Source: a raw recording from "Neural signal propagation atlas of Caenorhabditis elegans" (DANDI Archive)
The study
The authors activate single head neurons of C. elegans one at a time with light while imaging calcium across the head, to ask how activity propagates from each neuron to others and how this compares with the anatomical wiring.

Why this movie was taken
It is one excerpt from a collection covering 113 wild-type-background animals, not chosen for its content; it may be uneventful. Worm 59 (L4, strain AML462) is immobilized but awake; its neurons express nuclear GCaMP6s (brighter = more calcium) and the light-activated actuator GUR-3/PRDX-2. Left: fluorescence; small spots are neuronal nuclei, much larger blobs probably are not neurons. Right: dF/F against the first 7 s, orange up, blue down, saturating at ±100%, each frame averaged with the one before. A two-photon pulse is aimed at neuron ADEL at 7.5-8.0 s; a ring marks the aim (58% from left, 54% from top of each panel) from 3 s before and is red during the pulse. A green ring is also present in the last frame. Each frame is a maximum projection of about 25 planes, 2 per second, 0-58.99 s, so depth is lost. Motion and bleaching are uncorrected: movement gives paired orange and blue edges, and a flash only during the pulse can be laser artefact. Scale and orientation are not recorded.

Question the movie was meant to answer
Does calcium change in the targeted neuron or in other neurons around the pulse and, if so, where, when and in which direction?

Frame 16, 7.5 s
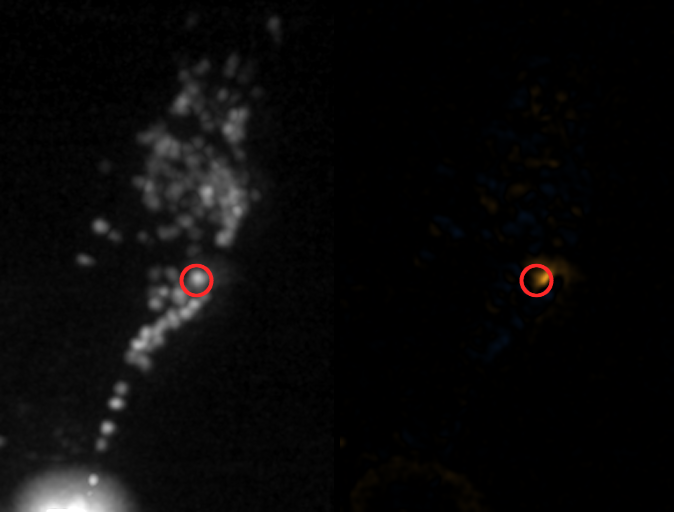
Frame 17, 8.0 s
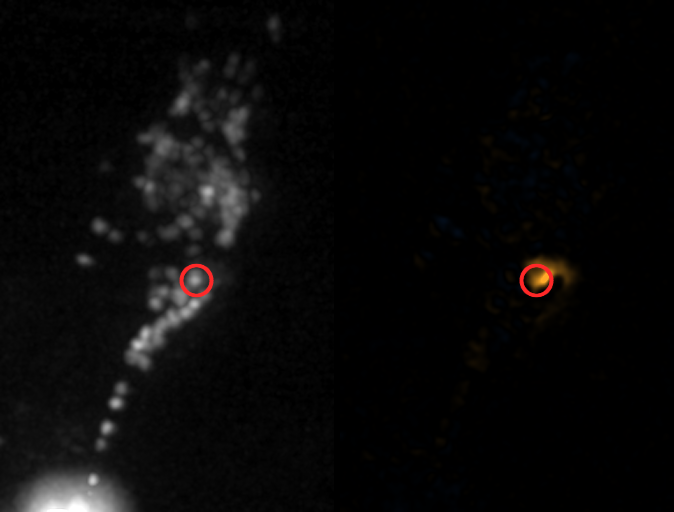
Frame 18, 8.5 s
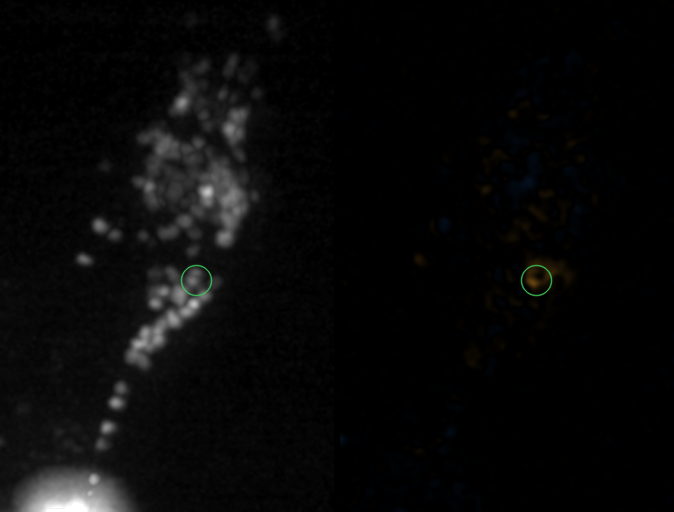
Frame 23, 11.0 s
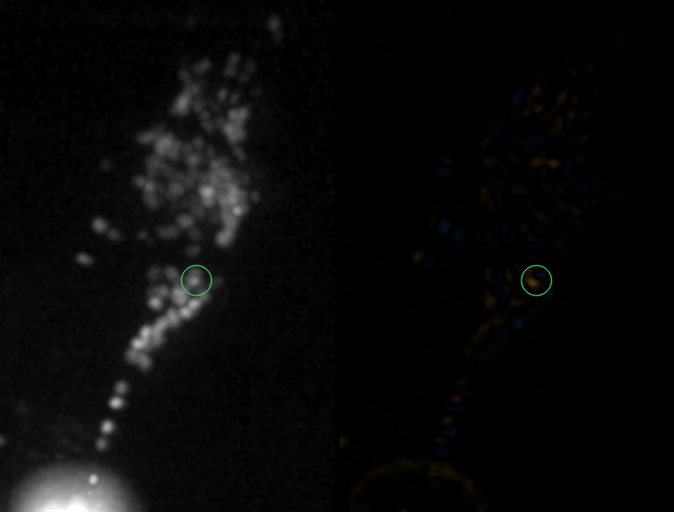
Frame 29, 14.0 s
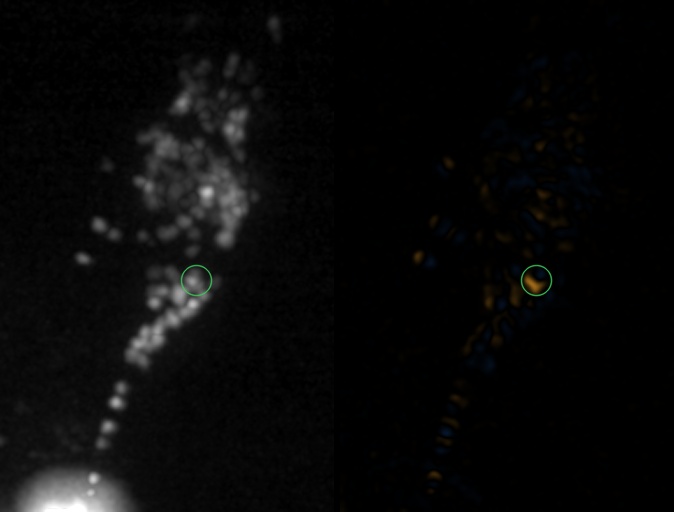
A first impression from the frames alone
Calcium at the target climbs steeply only 4-6 s after the light ends, plateaus, and half recovers within 51 s. Seen: after the pulse flash, a weak residual rise stays small to about 12.5 s. It then climbs to a plateau near 2.6-2.7 times rest at about 20-25 s and falls to about 1.8-1.9 times by the end, a decline that the clipped dF/F hides. Known: light excitation of GCaMP cannot build up after the light is off, and nuclear GCaMP6s delays and smooths calcium. Inference: a weak phase followed by a steep climb suggests a slowly accumulating or thresholded step. This could be lasting GUR-3/PRDX-2 signalling, a regenerative voltage-gated calcium entry, store release, or mild laser injury with recovery.

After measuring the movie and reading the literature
Targeted neuron's calcium climbs seconds after the light
After a half-second laser pulse at one worm neuron, the signal at that spot stays low for several seconds, then climbs and half fades within the minute; 4 of the 10 pulses measured, in 4 of 6 worms, showed such a slow climb, so it is probably an ordinary feature of this stimulation method when the target responds.

What cannot be tested comes first: there is no actuator-free animal, cytosolic sensor, dose series or depth-resolved stack here, so the cause of the delay is untested.

The laser-targeted spot did rise, and slowly. After registration and without clipping, it flashed to about twice rest during the pulse, fell to 1.08 by 8.5 s, stayed near 1.15-1.19 until about 12 s, climbed to about 2.3-2.7 at 19-30 s, and ended near 1.8-1.9. Half-rise was 8.5 s after pulse start. None of 200 control discs elsewhere climbed as much. The observation is confirmed.

The interpretation is weaker. A one-step rise from the pulse fits badly, but a smooth many-stage rise beginning at the pulse, plus a small early step, fits as well as the sigmoid. The pixels show late acceleration, not a threshold. The ring also holds two overlapping spots: mainly the upper rises early, while the lower, dark at rest, rises late and steeply. The maximum projection can therefore create or exaggerate the weak-then-steep shape by summing nuclei, although both spots climb late. In the upper spot the case for a delay over a plain exponential is modest. The averaging of neighbouring frames affects only the right panel, which I did not measure; the clip ends before recovery is complete.

Counting this one, 4 of 10 pulses in 4 of 6 animals show a clear late climb: ADEL, IL1VR, M2R and AVHL, with half-rises of 8.5, 6.4, 7.0 and 5.6 s. One unidentified target rises slightly. Five do not pass, including OLQVR, where motion is as good an explanation. IL1VR starts early at its brightest spot and so climbs gradually. Late climbs are thus not unique to ADEL, but I claim nothing for neurons in general.

The plainest explanation is several slow steps in series: light-made oxidants, PRDX-2 and GUR-3, calcium entry, nuclear entry and a slow indicator. The strain's authors propose second messengers but allow a direct channel, and say response times resemble odour responses. Native I2 neurons respond quasi-instantaneously to light. Both points argue against a fixed actuator delay. Laser injury is unlikely, not excluded.

The source paper requires autoresponses, says they vary, and uses the stimulated neuron's own trace in its kernels, which limits the practical consequence. Its captions suggest that such traces are plotted; I could not view them. What may be new is only the explicit latency at four targets. This is a real, mostly ordinary result.

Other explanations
1. Overlapping nuclei summed in the projection: about 50% as a contributor to the weak-then-steep shape, about 10% as the whole account of ADEL's late climb. For: two spots, mainly the upper rising early. Against: both spots have late midpoints, and late climbs occur at three other targets. It also leaves open that a neighbour was excited by the laser or by ADEL.
2. A thresholded or regenerative step (voltage-gated entry, store release): about 15% as necessary. For: sigmoid best for ADEL and IL1VR. Against: delayed exponential or a smooth cascade fits M2R and AVHL as well or better, and a cascade plus a small step equals the sigmoid for ADEL.
3. Laser injury with recovery: about 8%. For: outlasts the light, incomplete recovery in three of four. Against: IL1VR returns to or below baseline and the pulse is the study's routine one. Not excluded without actuator-free animals.
4. Light artefact, photochemistry, bleaching or motion: under 3% for ADEL. The flash is nearly gone by 8.5 s; shifts about 1 px; control discs do not climb. Motion does explain the OLQVR lead.
5. Network feedback or spontaneous activity: about 5%. Few other nuclei rise in the ADEL movie, but other movies contain off-target nuclei that do (maximum 2.10 times rest in IL1VR, 1.32 in M2R, 1.44 in AVHL).

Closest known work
Nearest: PMC10632145 (opened), same dataset, strain and pulse; uses and averages autoresponses. Left as new: only explicit latencies at four targets, if the unseen figures and supplement do not already show them.
PMC11228852, TWISP (opened): same strain and method; proposes reactive oxygen species and second messengers, with a light-gated channel as alternative; Fig. 8 plots stimulated neurons. Differs: says GUR-3-dependent GCaMP6s rise and fall times resemble odour responses, which speaks somewhat against an unusual delay.
PMC9521893 (opened): native I2 and PHA responses to blue light and peroxide; I2 described as quasi-instantaneous, PHA soma slower and longer. Differs: native receptors, continuous light, GCaMP3. The fast I2 response, which needs PRDX-2 and, per earlier work it cites, GUR-3, speaks against a delay fixed by GUR-3 itself.
PMC7755287 (search result only): peroxide inhibits LITE-1 photosensation; a different measurement.

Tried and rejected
OLQVR as a repeat: withdrawn after the control-disc test. Second AVHL-movie target as a negative control: withdrawn, no flash. Motion, saturation, flash and frame averaging as causes for ADEL: rejected; traces come from the unaveraged left panel. One-step exponential from the pulse: rejected in four of four climbing targets. True delay or threshold over smooth cascade: not established. Factorisation and Gaussian fits did not settle cell identity; 98% of the squared post-minus-rest signal is one spatial pattern, which speaks against two clearly different time courses. IL1VR and AVHL saturate in part (24% and 13% of ROI pixels); pixels removed in a check. At its peak spot IL1VR is already +20% at 1-4 s with tangent onset 0 s, so it climbs slowly rather than waits. Its delayed fit reached a parameter limit (tau 100), so that delay value is not used. Odd/even frame flicker affects CEPV-movie targets.

